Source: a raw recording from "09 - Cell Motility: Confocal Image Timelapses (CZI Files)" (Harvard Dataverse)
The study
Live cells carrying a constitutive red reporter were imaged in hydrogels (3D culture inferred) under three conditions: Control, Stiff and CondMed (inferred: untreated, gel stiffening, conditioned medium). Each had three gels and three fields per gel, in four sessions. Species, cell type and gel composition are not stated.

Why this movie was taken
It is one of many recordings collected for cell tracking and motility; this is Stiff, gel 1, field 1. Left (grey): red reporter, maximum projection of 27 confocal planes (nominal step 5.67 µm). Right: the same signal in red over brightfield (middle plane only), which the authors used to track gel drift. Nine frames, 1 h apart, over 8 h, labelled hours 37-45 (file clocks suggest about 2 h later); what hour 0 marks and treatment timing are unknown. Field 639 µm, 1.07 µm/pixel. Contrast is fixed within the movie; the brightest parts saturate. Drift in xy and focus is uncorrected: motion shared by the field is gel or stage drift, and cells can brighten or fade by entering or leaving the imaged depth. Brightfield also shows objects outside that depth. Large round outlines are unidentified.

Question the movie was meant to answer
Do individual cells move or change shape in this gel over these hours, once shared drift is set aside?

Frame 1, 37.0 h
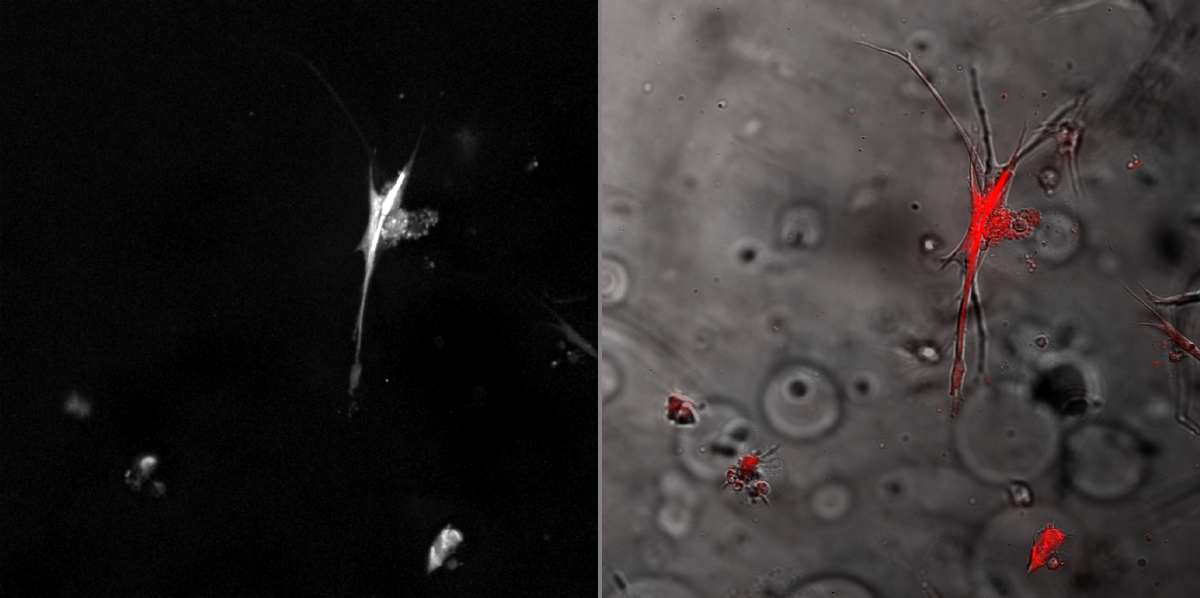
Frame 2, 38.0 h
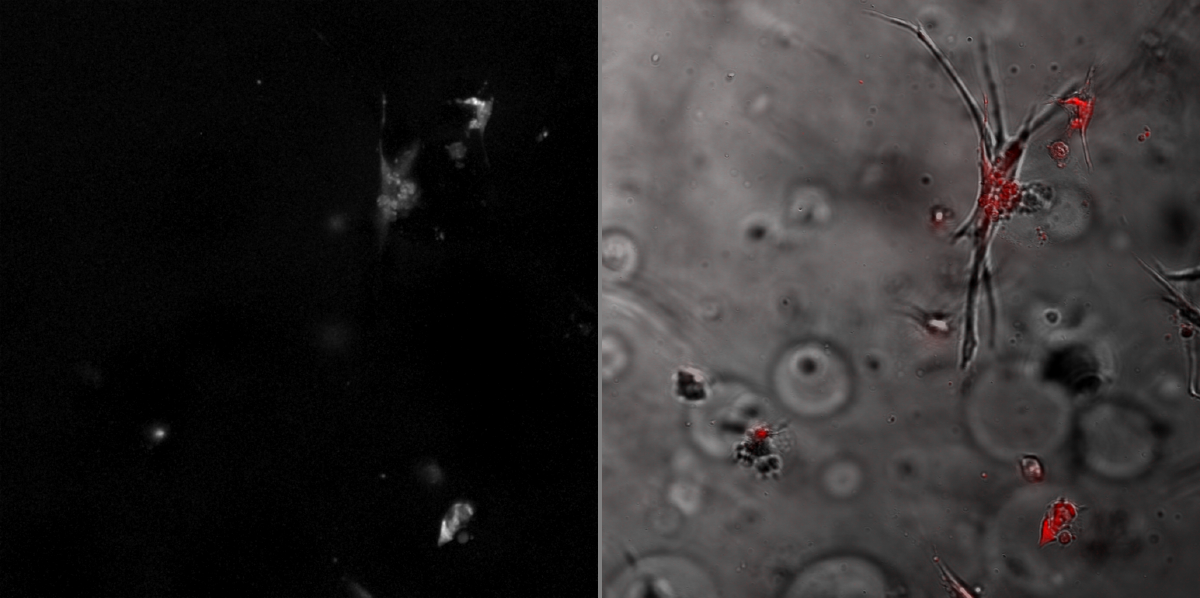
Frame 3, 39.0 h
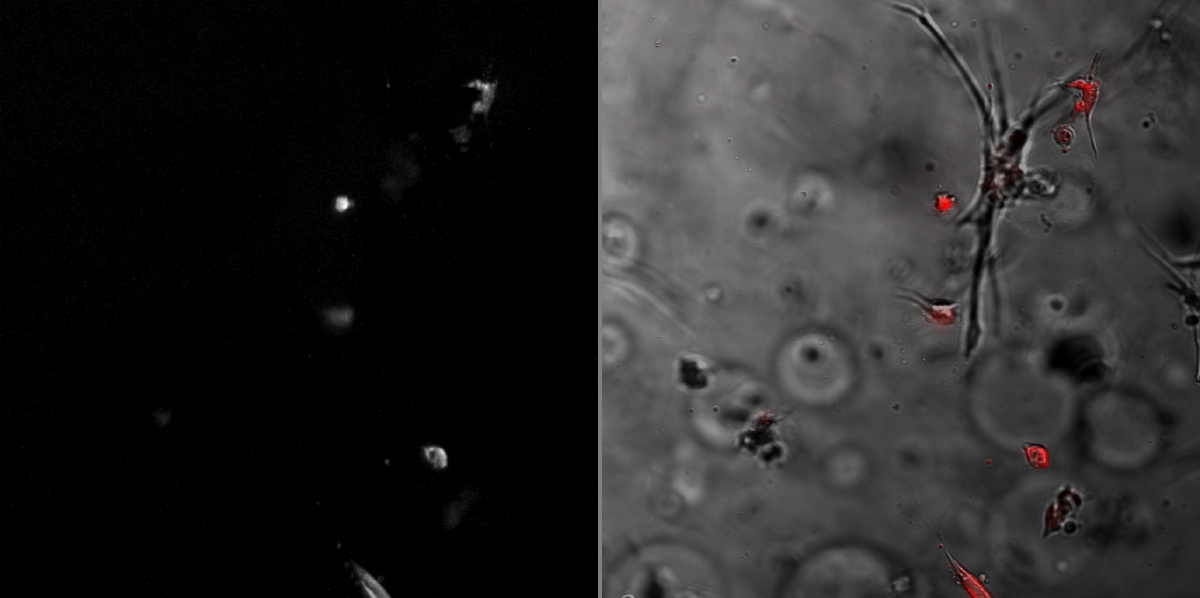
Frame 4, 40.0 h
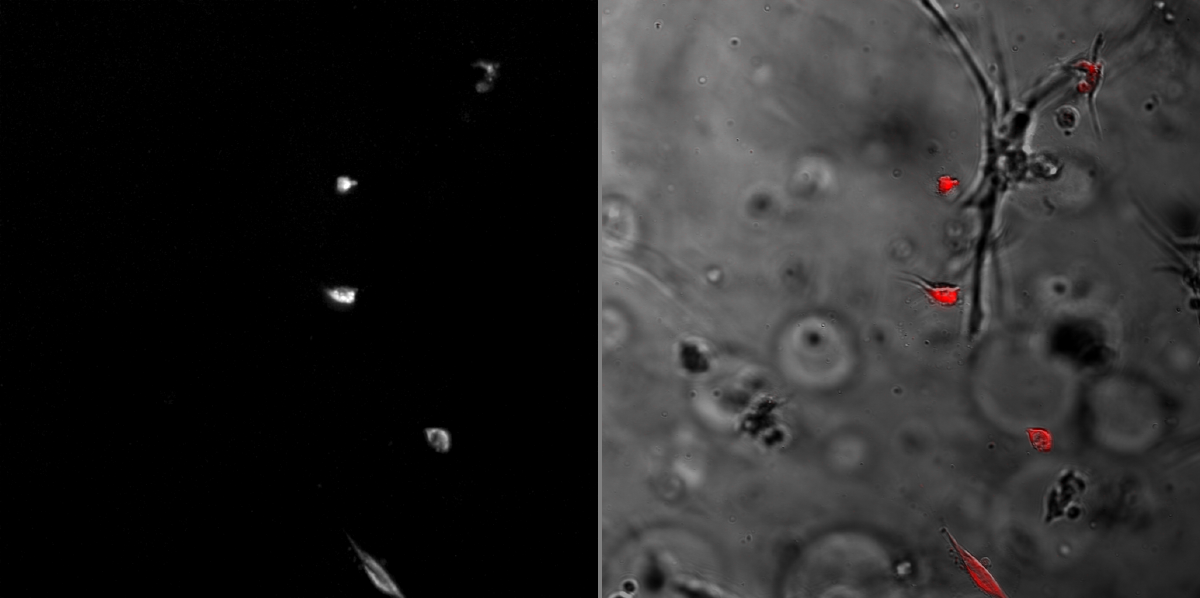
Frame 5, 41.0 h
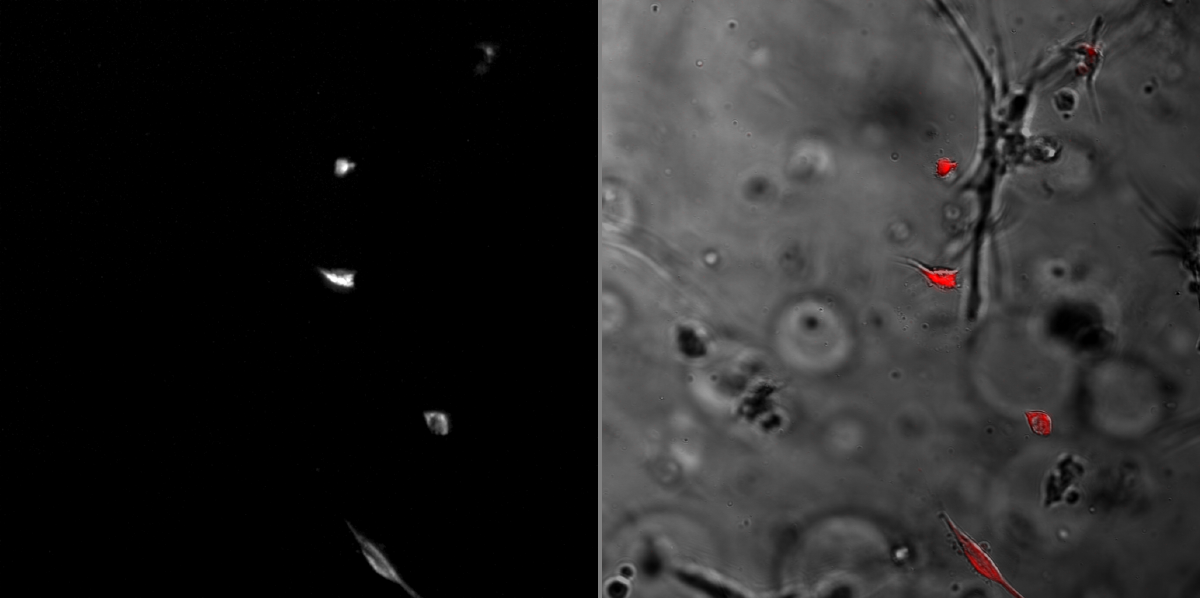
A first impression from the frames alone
Reporter leaves a cell whose outline stays readable in brightfield, which a nominally deep stack does not easily explain. Seen: the polarised cell is saturated at 37 h, mostly granular at 38 h and nearly dark at 39 h, yet its body and processes remain well contrasted in brightfield to 45 h. The tailed and rounded cells have outlines but little reporter at 37-38 h, then become bright by 39-40 h. From the stated settings, 27 planes at 5.67 µm cover about 147 µm. A brightfield plane in the middle should therefore show objects well inside the projected depth. A cell only moderately out of focus should still appear in a maximum projection. Inference: either the effective fluorescence depth is much thinner than nominal or offset from the brightfield plane, or the polarised cell really lost cytosolic reporter. The opposite changes in neighbouring cells favour the depth explanation, but the geometry leaves lysis more open than the notes suggest.

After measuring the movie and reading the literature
Cell probably goes dark by drifting out of depth
A bright branched cell seems to lose its red label within two hours, but all ten red objects followed in the same field fade, appear, or do both as their brightfield focus changes, so drift of the gel in depth is the likely cause, although no depth data are available to prove it and leakage from this one cell cannot be ruled out.

The decisive test, z profiles from the original stacks, could not be run. A second test, the sign of brightfield defocus, did not support my first argument: leaving objects do not show clearly opposite contrast from entering ones. What follows rests on counts and timing.

Seen: a branched cell, saturated red at 37 h, falls from 293 to 55, 3.8 and 0.1 units by 40 h, while tailed, rounded and small neighbours rise from near zero to 98, 68 and 64. The brightfield outline persists but is not well kept: fine contrast drops from 1.21 to 0.49 over the same frames and stays near 0.43. In an automatic census 10 of 10 tracked red objects in this field change strongly: five leave, three enter, two do both. Red and sharpness correlate positively in 10 of 10, at 0.67 or more in 8. Entering cells appear as dim broad discs, then sharpen.

Across six movies, 26 of 40 objects show such large red changes, with positive correlation in 26 of 26 and 0.67 or more in 21. The effect is strong in one conditioned-medium gel (9 of 9) and one other stiff gel (5 of 8), rare in two movies including a control (1 of 4 each), and absent in one (0 of 5). Objects within a field are not independent. A session-wide red dip of 30-40% that recovers is a separate, smaller effect.

Inferred: the gel drifted in depth and carried objects through a limited imaged layer. I give this 93% for this cell.

Against: at 38 h the body had lost over 80% of its red while keeping 83-90% of its sharpness, so red led the blur. A conditioned-medium cell did the same, while two objects in another stiff gel blurred before fading. Sharpness also tracked red poorly in the rounded cell and a conditioned-medium filament. These cases prevent a firm choice between a thin layer near the brightfield plane (about 60%) and a thick or offset one. The first reader was right that the nominal geometry is puzzling, and right to favour depth. That lysis is left notably open is not supported, because one cell leaking does not explain the other nine objects; still, leakage during defocus is not excluded (5%), as the cell never returns.

A maximum projection through limited depth could itself produce the disappearance. The record already warns of this. The nearest paper I opened, PMC5943362, treats focal drift in yeast brightfield movies. Nothing biologically new is left; the practical message is that red-cell counts and losses in these projections need z checks.

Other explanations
Real loss of cytosolic reporter from the body (lysis, blebbing), alone or coinciding with drift: about 5%. For: red led the blur at 38 h; red turned granular; it never returned; an outline persists. Against: 9 other tracked objects in the field also change strongly, 5 of them appearing or passing through; the granules were already beside the body at frame 1 and also fade and blur; the same pattern is in other movies.
Thick stack offset from the brightfield plane: about 35%, as a version of the drift explanation. Not excluded.
Session-wide gain or lamp change: real but minor, 30-40% with recovery.
Bleaching: about 1%; neighbours brighten and controls recover.
Individual migration in z: about 1%; 10 of 10 objects change and share lateral drift.
Saturation, or spliced frames: under 1%; saturation hides the true starting level, so the true loss is larger.

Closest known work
PMC5943362 (opened, passages) is the nearest paper opened: thermal drift defocuses time-lapse images; it compensates 40 um of focal drift over 24 h. Same: axial drift of a living sample degrades images. Differs: yeast in brightfield; no hydrogel and no projected fluorescence disappearing. Left as new: nothing of general interest, only the object counts for these movies.
PMC5018081 (opened, passages): corrects bulk movement in kidney explant tracks. Same: shared motion must be removed. Differs: no disappearance through depth.
PMC5358112 (not opened, abstract): culture that limits z-space for long confocal imaging.
PMC5472168 (not opened, abstract): background drift correction, relevant to the session dip only.

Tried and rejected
Against or limiting my reading:
- Body at 38 h: 16-19% red with 83-90% sharpness.
- Brightfield defocus sign did not separate leaving from entering objects; earlier claim withdrawn.
- Rounded cell: rho 0.40 over frames 1-4 and 0.18 over nine frames, because sharpness falls (0.92 to 0.58) while red stays near maximum.
- CondMed: upper filament rho -0.47; another cell rho 0.13; lower cell loses red while still sharp; one object is sharp (1.23) at 17% red before brightening.
- Stiff Gel2: two objects blur before their red falls.
- Specificity: among 14 objects with smaller red change, rho is 0.67 or more in 6 and negative in 5, so the sharpness measure is imperfect and slow trends can correlate without large depth loss.
- Blur-kernel distances (roughly 30-80 um at frame 2) depend on a simple cone model and have R2 0.77-0.92; no thickness quoted from them.
- First body window included spill-over from the rounded cell; repeated smaller.
- Late dark silhouette: haze 0.28 over the body, 4.98 to its left, but 0.13 in another dark area; not evidence that the cell is intact.
- Whole-field brightfield contrast was too coarse to use.
Projection: yes, a maximum projection of a limited depth can by itself produce this disappearance, and it hides z position. Single-plane brightfield blur is not itself a product of projection.

